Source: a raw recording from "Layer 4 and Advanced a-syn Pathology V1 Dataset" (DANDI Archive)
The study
Alpha-synuclein preformed fibrils (PFFs), which seed Lewy-like aggregates, were injected into mouse primary visual cortex (V1), and neuronal calcium was imaged there in vivo months later. Layer 4 was followed in Scnn1a-Cre:GCaMP8s mice and advanced pathology in Thy1-jRGECO1a mice.

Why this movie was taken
It is one of many runs collected to follow V1 activity after injection. This is a spontaneous run (session 12mpi-spont02), 12 months after injection, in live Thy1-jRGECO1a mouse 1165; the file does not say whether it received fibrils or was a control. Two-photon imaging of jRGECO1a, a red calcium indicator in excitatory neurons, brighter when they fire; it does not label aggregates. Left: fluorescence, fixed contrast. Right: same field, dF/F above each pixel's 30th percentile in this clip, black 0% to white +50%; fine speckle is noise, embossed edges tissue motion. Excerpt: raw frames 7-606 of 3000 (10 Hz), four averaged per frame, 150 frames, 0 to 59.6 s. Frames were rigidly aligned (shifts up to 9 px) and smoothed in time and space; bleaching was not corrected. Scale not recorded; orientation may be rotated or mirrored. No stimulus is listed.

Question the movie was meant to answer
What spontaneous calcium activity, if any, do excitatory neurons in this V1 field show, where and when?

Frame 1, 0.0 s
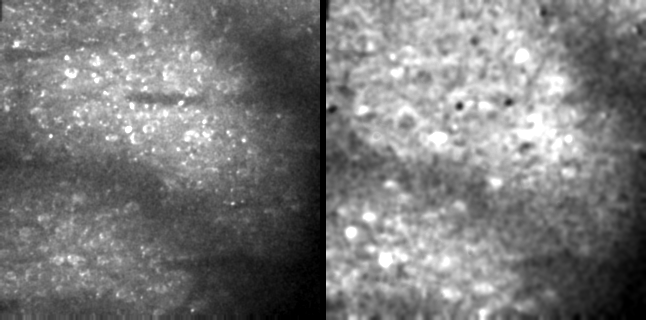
In this patch of mouse V1, excitatory neurons carry jRGECO1a, whose fluorescence rises when spikes open voltage-gated channels and calcium enters. Many cell bodies appear as rings because the indicator is largely kept out of the nucleus. Between them, dendrites and axons too fine to resolve form the hazy neuropil, whose signal pools the activity of many cells. Small, intense dots may be indicator trapped in lysosomes, as reported in Thy1-jRGECO1a lines [PMC6181368], so resting brightness alone does not mean firing. The narrow dark slit among the somata is probably a vessel, and the broad dark bands are probably shadows of larger surface vessels.

With no stimulus listed, the run asks what recurrent circuits and brain state generate on their own, 12 months after injection. Whether this mouse received fibrils is unknown, and aggregates are unlabelled.

The tissue starts bright: dF/F is elevated through most of the neuropil, and a scattered minority of soma-sized spots reach the top of the scale, clustering on one flank of the brighter cell field. Those compact spots suggest strongly active cells. The raised background is weaker evidence, because the clip opens less than a second into the recording, before most bleaching, and shadowed margins with few visible cells share it. A later fall and repeat is needed to show shared firing.

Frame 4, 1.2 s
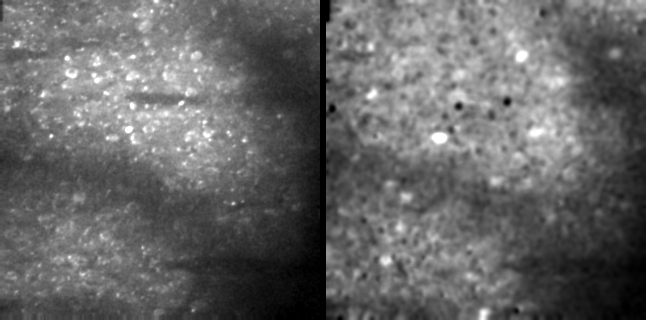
The raised signal declines in both fields but does not end within the first second. Neuropil dF/F falls from about 34 to 27% in the upper field and 32 to 22% in the lower by 1.2 s, with the largest single step before 0.4 s. Fading shared firing could contribute, but shadowed tissue dims along with the cell fields, so bleaching at the start of the scan probably accounts for much of it. Calcium-bound jRGECO1a bleaches readily, and thin axons more than somata [PMC4846379].

The cell bodies do not fade together. In the lower cell field, two strongly active somata lose about half of their signal by 0.4 s and most of it by 0.8 s, and a third declines steadily through 1.2 s, whereas one beside the central shadow band stays at the top of the scale, so it is probably still firing. Meanwhile a few others brighten as the background falls, including one within the upper shadowed region by 1.2 s.

This cell-by-cell divergence shows that individual neurons are changing their firing on top of the shared decline.

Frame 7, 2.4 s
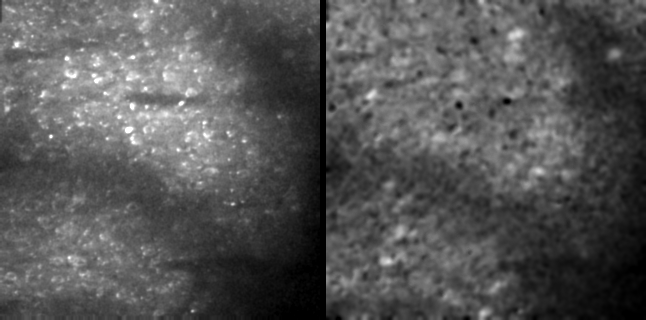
The signal keeps settling, but single neurons still fire against the falling background. Neuropil dF/F declines through most of the field up to 2.4 s, which fits fading shared input, although early bleaching probably contributes much of it.

The soma beside the central shadow band shrinks from saturation at 1.2 s to nearly background at 2.4 s. Somatic signals in Thy1-jRGECO1a mice halve in about 0.15 s once firing stops [PMC6181368], so a fade this slow suggests that the cell kept spiking at a falling rate until about 2 s, rather than stopping and slowly clearing calcium.

Other cells take over briefly. In the upper cell field, one bright soma fades by 1.6 s while a close neighbour rises, peaks near 2.0 s and dims. A soma at the lower flank also peaks near 2.0 s, within a patch of neuropil that stays relatively raised. The soma in the upper shadow holds its signal, so it probably continues firing. Such staggered timing suggests sparse, cell-specific spiking; focus shift alone would not readily produce it.

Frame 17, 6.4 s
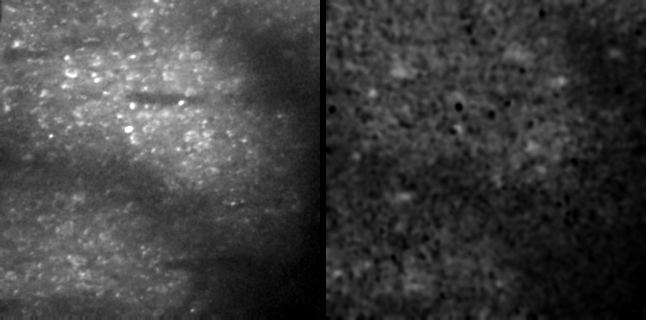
The tissue reaches its dimmest state so far, but by an uneven path. Neuropil dF/F falls by 3.6 s, sags further at 5.2 s, recovers by about the same modest amount in both fields at 5.6 s, then drops across both by 6.4 s. Bleaching alone would not produce that rebound, so weak shared input probably rides on the slower decline, though a slight focus change could mimic part of it.

Individual neurons keep taking short turns. A soma in the central shadow band peaks near 3.6 s, and one at the end of the vessel slit near 4.0 s. Two somata below the slit flash together at 4.4 s and are gone by 5.2 s, then one at the lower flank is active at 5.2 to 5.6 s. These probably reflect brief spike bursts. The upper-shadow soma fades gradually, is nearly lost by 4.8 s and returns by 6.0 s, so it probably fires in separate bouts.

The two most persistent dark pits coincide with intense dots that barely change while the neuropil around them is raised, which suggests calcium-unresponsive indicator.

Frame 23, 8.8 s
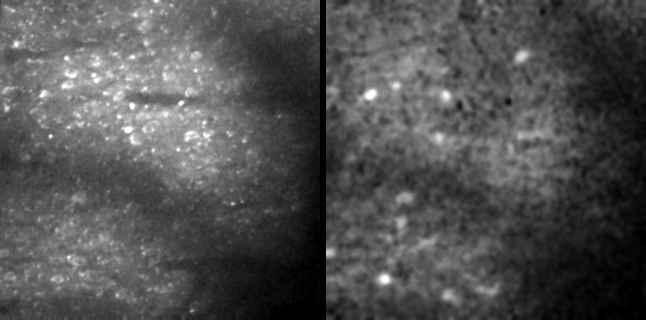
The network climbs out of its quiet state in two steps, each recruiting different neurons. By 7.2 s neuropil dF/F rises mainly in the upper field, while a few somata on its outer flank and one in the lower field brighten. By 8.0 s the shared signal has collapsed and most of these cells have dimmed.

A second, wider rise follows. A soma at the vessel slit and another near the upper shadow are already brightening at 8.0 s, before the neuropil recovers. By 8.8 s both fields are raised and more somata have joined, including a pair in the central shadow band. The bright lower-field soma is now a neighbour of the earlier one.

Bleaching cannot produce such rises, so this supports shared, fluctuating recurrent or state-related drive. However, rings sharpen around 8.0 s, so a focus shift may exaggerate the changes. The dark pits also weaken or change then, so I gave unresponsive indicator too much weight; motion probably contributes.

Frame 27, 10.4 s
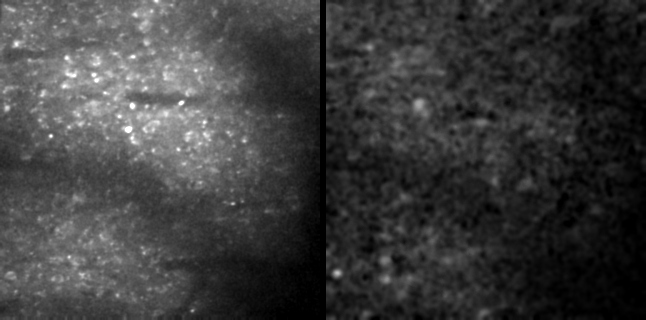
The shared activity peaks and then collapses, handing off between neurons as it goes. Neuropil dF/F climbs a little further at 9.2 s in both fields, eases at 9.6 s, and by 10.4 s is back at its level before the rise. Thy1-jRGECO1a signals halve in about 0.15 s after firing [PMC6181368], so this fall over roughly a second probably tracks shared firing that tapers off.

The early recruits drop out first: the outer-flank soma and the one at the vessel slit, bright at 8.8 s, are gone by 9.6 s. Others then peak at 9.6 s, one at the lower border of the upper field and one beyond the slit. In the lower field two neighbours also change places: the soma bright at 8.8 s fades from 9.6 s while the one that fired near 7.6 s rises again and peaks at 10.0 s. A soma at that field's edge brightens only as the population goes quiet, so single cells can fire outside the shared event.

Embossing strengthens around 9.6 s and fades with the signal, so tissue motion may distort some spots. The animal probably moved, and arousal could have contributed to the event, but no behaviour is recorded here.

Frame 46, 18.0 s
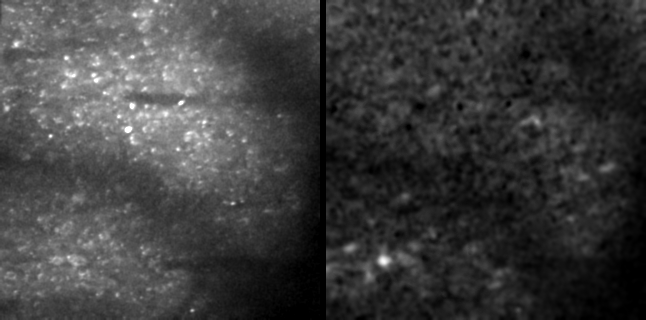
The network rebounds almost at once, with neuropil dF/F rising across both fields at 11.6 s and collapsing by 12.8 s. The cells stay sharp, and a second broad rise so soon after the last strengthens the case for recurring shared input, which bleaching cannot produce. A weaker rise at 14.4 s, accompanied by diagonal embossing, sinks by 15.2 s. A third follows at once, peaking in both fields at 16.0 s with the cells again sharp, and fades by 17.2 s. Shared input therefore probably returns every few seconds.

Single neurons also fire off the peaks. One in the upper shadow is bright at 12.8 s, in a neuropil trough, and another near the upper corner lights up at 16.8 s. An elongated cell in the dim tissue beyond the upper field's flank fires strongly at 11.6 s and again near 17.2 s. A soma in the central shadow band stays above its own baseline throughout, strongest near 11.6 s, suggesting repeated or tonic firing.

In the lower field, two adjacent somata, both faintly raised at 10.4 s, diverge: one is bright at 11.6 s, the other near saturation at 18.0 s with modestly active neighbours. The wider neuropil is modestly raised then, so this last burst may combine local recruitment with weak shared drive.

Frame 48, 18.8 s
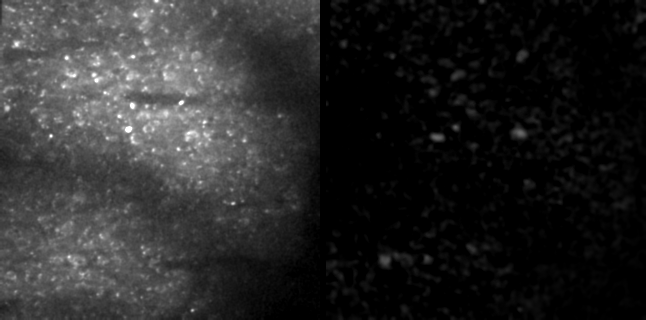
The network drops into its quietest state so far: neuropil dF/F falls across both fields by 18.4 s and is mostly at or below its baseline by 18.8 s. This probably reflects a pause in shared input followed by calcium clearance, on a background that bleaching has already lowered. Some soma rings also look sharper at 18.8 s, so a focus shift may deepen the fall and make some cells appear newly active.

The lower-field soma stays bright at 18.4 s, then loses most of its signal by 18.8 s, so its strong firing has probably ended. Meanwhile, a soma at the upper field's lower border brightens by 18.4 s and remains above the falling background at 18.8 s. It is the best candidate for independent spiking. Two ring-shaped somata that stand out only at 18.8 s, one below the vessel slit and one on the upper flank, are less certain, because sharper focus could produce the same change.

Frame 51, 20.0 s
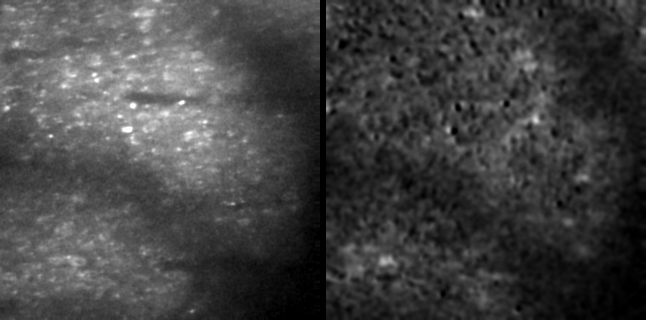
The network leaves its quiet state, with single cells leading and the shared signal following. At 19.2 s the neuropil is still at its floor, yet the soma below the vessel slit has brightened since 18.8 s and stays strong at 19.6 s. The one on the upper flank brightens more modestly and holds its signal to 19.6 s. Both are ring-shaped somata I had suspected of being focus artefacts, but their continued rise while the rings stay similarly sharp makes firing more likely. The lower-border soma I favoured has nearly faded by 19.2 s, so its activity was brief.

Neuropil dF/F then lifts across both fields at 19.6 s and further at 20.0 s, probably as shared input returns. Tissue motion grows alongside it: by 20.0 s cells are smeared and the intense dots have become dark pits with bright edges. The animal probably moved, and arousal could drive the rise, but axial displacement could also inflate it. The slit soma's apparent loss and new bright spots at 20.0 s are therefore not reliable evidence of firing changes.

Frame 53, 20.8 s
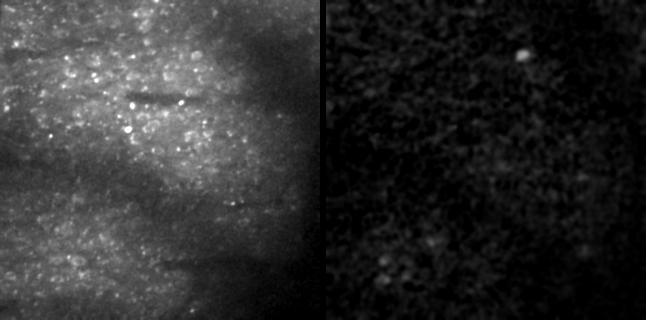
The network falls back to its floor, leaving essentially one neuron strongly active. Neuropil dF/F loses about a third of its height by 20.4 s, then collapses across both fields by 20.8 s, just as the smearing and dark pits vanish and the cells become sharp again. Thy1-jRGECO1a signals halve in about 0.15 s [PMC6181368], so the end of shared firing could account for so quick a loss. Its match to the tissue settling still means that axial displacement may have inflated the preceding rise.

The exception is the upper-flank soma, near the upper shadow. It forms a compact bright body in the same place where it was already raised at 18.8 to 19.6 s, before the motion, and where a smeared patch persisted at 20.0 and 20.4 s. It was therefore probably firing for about two seconds and strengthened as the neuropil fell, which suggests cell-specific spiking.

In the lower field, the bright patch gives way to a few faint somata, perhaps residual calcium or weak firing.

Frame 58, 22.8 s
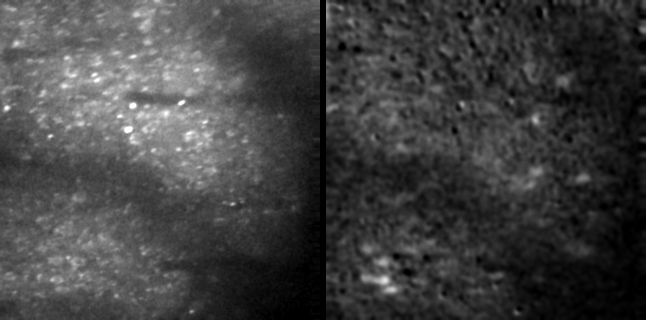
Single neurons carry most of the activity while the shared signal stays low, until tissue motion returns. The soma on the upper flank holds its signal at 21.2 s, fades by 21.6 s and is gone by 22.0 s, as expected if it stopped spiking and cleared its calcium.

In the lower field, one of the faint somata from 20.8 s brightens sharply by 21.2 s and saturates from 21.6 to 22.4 s, with its ring also brightening in raw fluorescence. It was therefore probably starting to fire, not merely holding residual calcium. A burst or sustained spiking is likely, though clipping hides any change in rate. Weaker somata, including one at the end of the vessel slit, peak around 21.6 s with a slight neuropil rise, suggesting modest shared input.

Neuropil dF/F climbs again at 22.4 and 22.8 s, but cells smear and dark pits reappear, as at 20.0 s. Arousal linked to movement could drive this, but displacement could also produce it. The saturated soma's breakup into streaks at 22.8 s does not show that it stopped firing.

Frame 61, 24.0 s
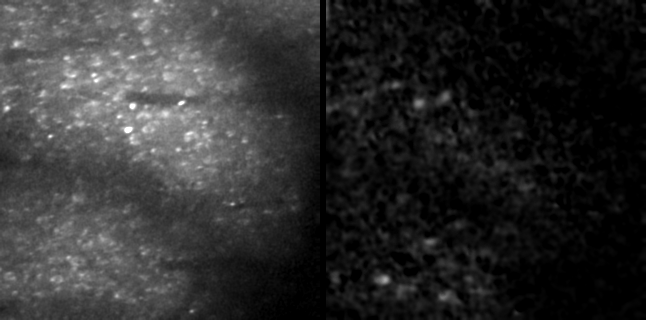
The network sinks back toward its floor, but small groups of neurons stay active. Neuropil dF/F changes little until 23.2 s, then falls through 23.6 to 24.0 s, first on the upper field's outer flank. That stepwise loss is compatible with shared firing stopping and calcium clearing, although the tissue settles over the same frames, so displacement may have inflated the earlier level.

Beside the near end of the vessel slit, two neighbouring somata rise against this fall. One is faint at 23.2 s, peaks at 23.6 s and is fading by 24.0 s, while its neighbour appears by 23.6 s and holds. Their staggered courses suggest separate brief bursts, possibly with common local input. The lower-flank soma remains bright through 23.6 s, then nearly vanishes.

In the lower field, two somata peak near 23.6 s and dim. A third is weak at 23.2 to 23.6 s but bright at 24.0 s, in the same place and with the same ring as the cell that saturated at 22.0 s. That neuron probably paused for about a second and then began to fire again.

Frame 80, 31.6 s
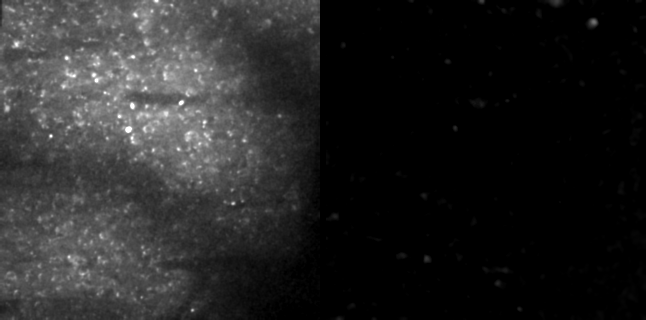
The network makes one more broad surge, then sinks to its lowest state so far. At 24.8 to 25.2 s neuropil dF/F is raised across both fields and several somata stand out, including two in or beside the central shadow band. The lower-field soma that had resumed firing brightens toward saturation near 24.8 s, and a neighbour joins it. Some smearing remains, so displacement may inflate the neuropil signal, but these compact bodies probably reflect shared drive recruiting a subset of cells.

The surge leaves in order. At 26.0 s the neuropil has almost gone, yet a soma in the upper field and one beside the central shadow band are still bright, and by 26.4 s most have collapsed. Two weaker shared rises follow, one favouring the upper field around 28.0 to 28.8 s and a more widespread one peaking at 29.6 s, before near-silence by 31.6 s.

One neuron near the upper corner peaks near 26.8 s, well after the surge, is faint at 28.0 s, lost at 29.2 s, then bright again from 30.0 to 31.6 s. It probably fires repeatedly while the population is quiet. Bleaching and slow focal drift may deepen the apparent silence.

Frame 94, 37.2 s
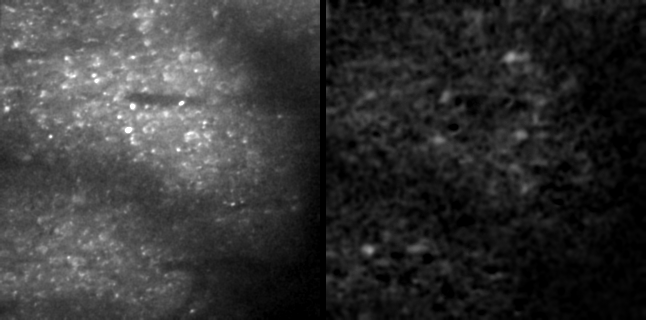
The network stays quiet at first, apart from a slight shared rise near 33.2 s that brings up a few somata, then becomes active in two larger episodes. The upper-corner neuron keeps its signal from 30.0 s through 34.4 s and is lost by 35.2 s, so it probably fires in a sustained bout of nearly five seconds, largely independent of the crowd.

Neuropil dF/F lifts across both fields to a peak at 34.8 s while the cells stay sharp, and is falling by 35.2 s. Compact somata in both fields peak as it falls, at 35.2 s, the strongest in the lower one, and most have faded by 36.4 s, consistent with a brief shared drive. Near the vessel slit, one soma rises from 34.4 s to a peak at 35.2 s; an adjacent one is bright at 36.4 s and fading at 37.2 s, probably a handoff between neighbours.

The upper-flank soma of 20.8 s is active again at 32.4 s and near 36.0 s, suggesting repeated bursts, and by 37.2 s the brightest point has moved to its neighbour. The broad neuropil rebound at 37.2 s argues against bleaching alone for the silence, but renewed smearing and dark pits mean motion probably inflates it.

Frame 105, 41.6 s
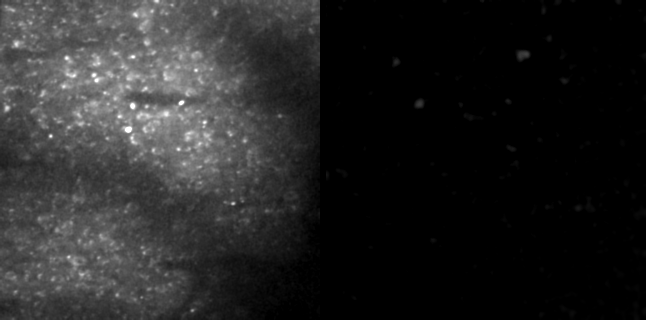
The network's shared activity peaks at 37.6 s, loses more than half its height by 38.0 s, then makes a small second rise at 38.8 s. Motion is strong at 37.6 to 38.4 s, breaking the neuropil into embossed patches, so the first peak is probably inflated. The second comes with sharp somata, so some shared firing probably does return. Neuropil falls sharply by 39.2 s and reaches its floor by 39.6 s, as expected if firing stops and calcium clears.

In the lower field, activity seems to pass between neighbours. The soma bright at 37.2 s dims while an adjacent one rises at 38.0 s, nears saturation at 38.8 s with a brighter raw ring, and disappears by 40.0 s, probably a strong spike burst. It lies where a soma was bright at 35.2 s, so this is probably the same neuron firing again.

A weak, brief neuropil rise follows at 40.8 s. The upper-flank soma brightens then and persists at 41.6 s, in the place where it was active near 36.0 s. Two somata on the slit's near side, bright at 38.8 s and lost by 40.0 s, reappear in place at 41.6 s, suggesting repeated bursts with little shared drive.

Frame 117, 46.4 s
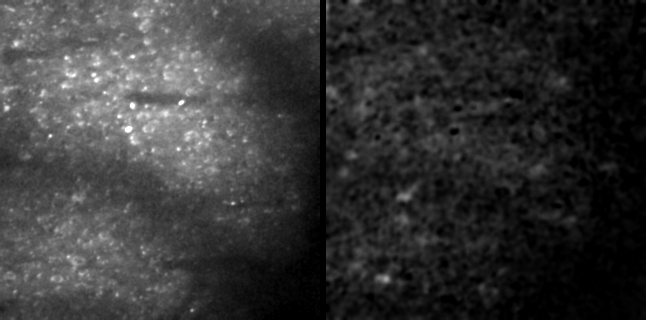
The network passes through two shared rises, with a few neurons firing between them. The somata active at 41.6 s are gone by 42.4 s, replaced by one below the vessel slit and several in the lower field. Their neuropil is only faintly raised and the upper field's is at its floor, so this is probably sparse, local recruitment.

Both fields lift at 43.2 s, but smearing and dark pits mean motion inflates that rise, and it largely collapses by 44.0 s as the tissue settles. A lower-field patch, bright before and after that collapse, more likely reflects firing; it fades by 44.8 s. One of the near-slit somata from 41.6 s then peaks again at 44.8 s in the same place, supporting repeated bursts.

Neuropil recovers at 45.6 s while the rings look sharp, and rises further by 46.4 s, so shared input probably returns despite some renewed motion. A soma at the lower field's upper edge brightens with a short oblique extension, perhaps calcium in a proximal dendrite.

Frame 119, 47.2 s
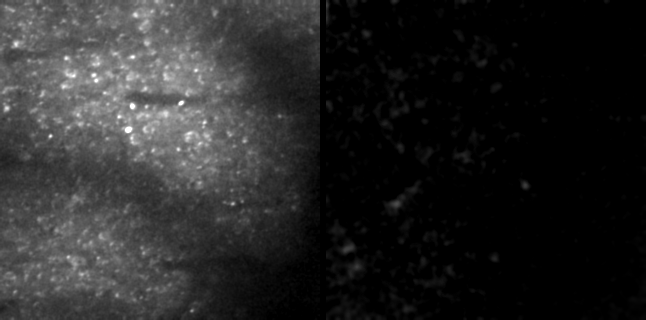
The network loses its shared signal in under a second. Neuropil dF/F eases by 46.8 s as the dark pits of displacement disappear, then collapses across both fields by 47.2 s. Shared input has probably stopped. Thy1-jRGECO1a signals halve in about 0.15 s [PMC6181368], so calcium clearance alone can explain so quick a fall, and the cells stay about equally sharp through it.

One neuron's process outlasts the crowd. The oblique extension at the lower field's upper edge is a longer, more even streak at 46.8 s and is still faintly raised at 47.2 s, brightest at its lower end. That persistence supports calcium in a dendrite, but I was too confident about where its soma lies: the bright body of 46.4 s no longer stands out as a body at 46.8 s, and a small axial shift could bring different parts into focus.

The brightest lower-field soma fades by 46.8 s, suggesting its burst had ended. A small spot below the upper field at 47.2 s may be brief firing, but it needs to persist.

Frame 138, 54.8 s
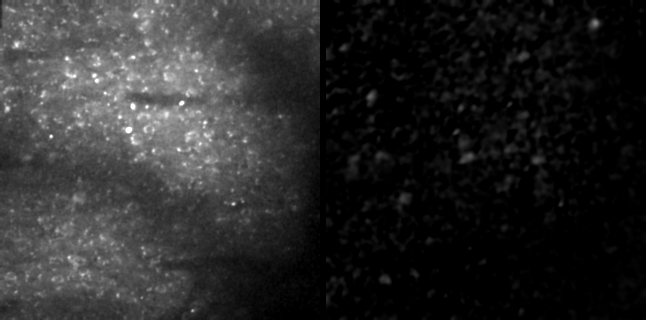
The network falls almost silent, then restarts in a few lower-field neurons before weak shared activity returns. Neuropil is at or below baseline through 48.4 to 49.6 s, probably a pause in shared input, though bleaching may deepen it. Two neurons fire within that silence: the spot below the upper field grows into a compact soma at 47.6 to 48.0 s and is gone by 48.4 s, and one in the lower field brightens near 48.8 s. The cells are sharp and the surroundings dark, so both are good candidates for independent spiking.

By 51.2 s several lower-field somata are bright. Two are strongest near 52.0 s, with a slight rise confined to the neuropil around them, and all have faded by 53.6 s. This suggests short, staggered bursts in a local group with little drive to the upper field.

Neuropil dF/F then lifts faintly across much of the field, peaking near 54.0 s, and favours the upper field by 54.8 s, where compact somata appear. The upper-corner neuron that fired through 34.4 s is bright again. The partial recovery argues against bleaching alone. At the lower field's upper edge, a soma rises from 52.4 s, peaks near 54.0 s and fades. It overlaps the earlier oblique streak, so it may be that dendrite's parent cell, but a slight shift prevents certainty.

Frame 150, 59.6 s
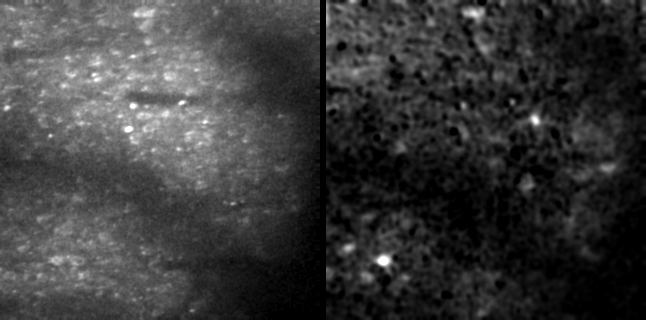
The network falls quiet again, then ends the clip in a broad rise that begins together with tissue motion. Neuropil dF/F sinks by 55.6 s and, apart from a slight lift at 56.8 s, stays near its floor through 57.6 s, while a few neurons keep firing: the upper-corner neuron peaks near 55.6 s and fades after 56.0 s, one on the upper field's outer flank fires strongly from 56.4 to 57.2 s, and a lower-field soma stays modestly raised until it is lost at 58.0 s.

Cells begin to smear at 58.0 s, when the background has only started to rise, and both fields are clearly raised by 58.4 s. Smear and signal thus start within about half a second of each other, too close to say which leads. Movement or arousal may recruit V1, but dark pits at 58.8 and 59.6 s mean deeper displacement may contribute. A soma just beyond the slit and another in the lower field, a neighbour of the earlier one, strengthen in place from 58.8 to 59.6 s, so they are probably bursting. The clip ends before any decay, leaving the size of this shared event uncertain.

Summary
Excitatory V1 neurons report spiking through jRGECO1a: calcium entry brightens individual somata, while the neuropil pools signal from many dendrites and axons. Here a fluctuating shared signal coexisted with sparse, staggered firing by single cells. Neuropil dF/F started high and fell, fast over the first seconds and more slowly to about 26 s. On top of that decline it rose and collapsed repeatedly, each time by a few per cent of the brightness, with peaks near 9.2, 11.6, 16.0, 20.0, 22.8, 24.8, 34.8, 37.6, 43.2 and 46.4 s and lows near 18.8, 26.8, 31.6, 39.6 and 47.6 to 50.8 s. Each rise probably reflects recurrent or state-related input recruiting different subsets of cells. Spontaneous clips from another session of this mouse and from another mouse fluctuate by a similar amount. Between rises, a few neurons stayed active, such as the upper-flank soma at 20.8 s and lower-field somata at 21.6 to 22.4 and 51.2 s. The high opening deserves caution: the clip begins under a second into the recording, shadowed tissue dims about as much as the cell fields, and the cells are not blurred at 0.0 s, so early bleaching is a likelier cause than focus or firing alone.

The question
The movie answers the question partly. Spontaneous activity is present: compact somata brighten for about one to a few seconds in both cell fields, often at staggered times. The clearest evidence comes when neuropil is low and cells are sharp: one upper-flank soma at 20.8 s, one lower-field soma peaking at 22.0 s, the upper-corner neuron for nearly five seconds from 30.0 s, a few upper-field somata at 41.6 s, and one below the upper field at 47.6 to 48.0 s. Shared activity is supported by rises while cells stay sharp, at 8.8, 11.6, 16.0, 34.8 and 46.0 s, but its size is uncertain because motion accompanies many others, including 20.0, 37.6, 43.2 and 59.6 s. Spike counts, dim cells and shadowed regions remain unresolved. Nothing here shows an effect of fibrils.

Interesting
1. Some neurons fire repeatedly. Somata brighten at matching positions on the upper flank (8.4, 20.8, 32.4, 36.0, 41.2 s), at the upper corner (16.8, 26.8, 30.0 to 34.8, 55.6 s) and in the lower field, where two neighbours alternate (one at 7.6, 10.0, 18.0, 35.2, 38.8, 59.6 s; the other at 9.2, 22.0, 24.8, 46.0 s). This could mean a highly excitable or well-connected minority. Confidence is high that positions repeat, moderate on the cause. Motion-corrected traces from all 3000 frames and other sessions, compared with shuffled event times, would test it.

2. Shared rises and tissue motion tend to coincide, and neither clearly leads: at 58.0 to 58.4 s smear and signal begin together, while near 8.8 and 46.0 s the neuropil is already high before the smear. Arousal could drive both, or displacement could inflate the signal. Confidence is moderate that they are associated, low on cause. Simultaneous running and pupil recording, with a calcium-insensitive reference fluorophore, would separate them.

3. Intense dots barely change while the neuropil and nearby somata fluctuate, so they appear as dark pits in dF/F when the neuropil is raised, and more so during motion. They may be lysosomal jRGECO1a, known from Thy1-jRGECO1a mice [PMC6181368], or, in an older mouse, autofluorescent lipofuscin. Confidence is moderate that they are not firing, low on identity. Emission spectra, unlabelled age-matched controls and LAMP1 staining would help.

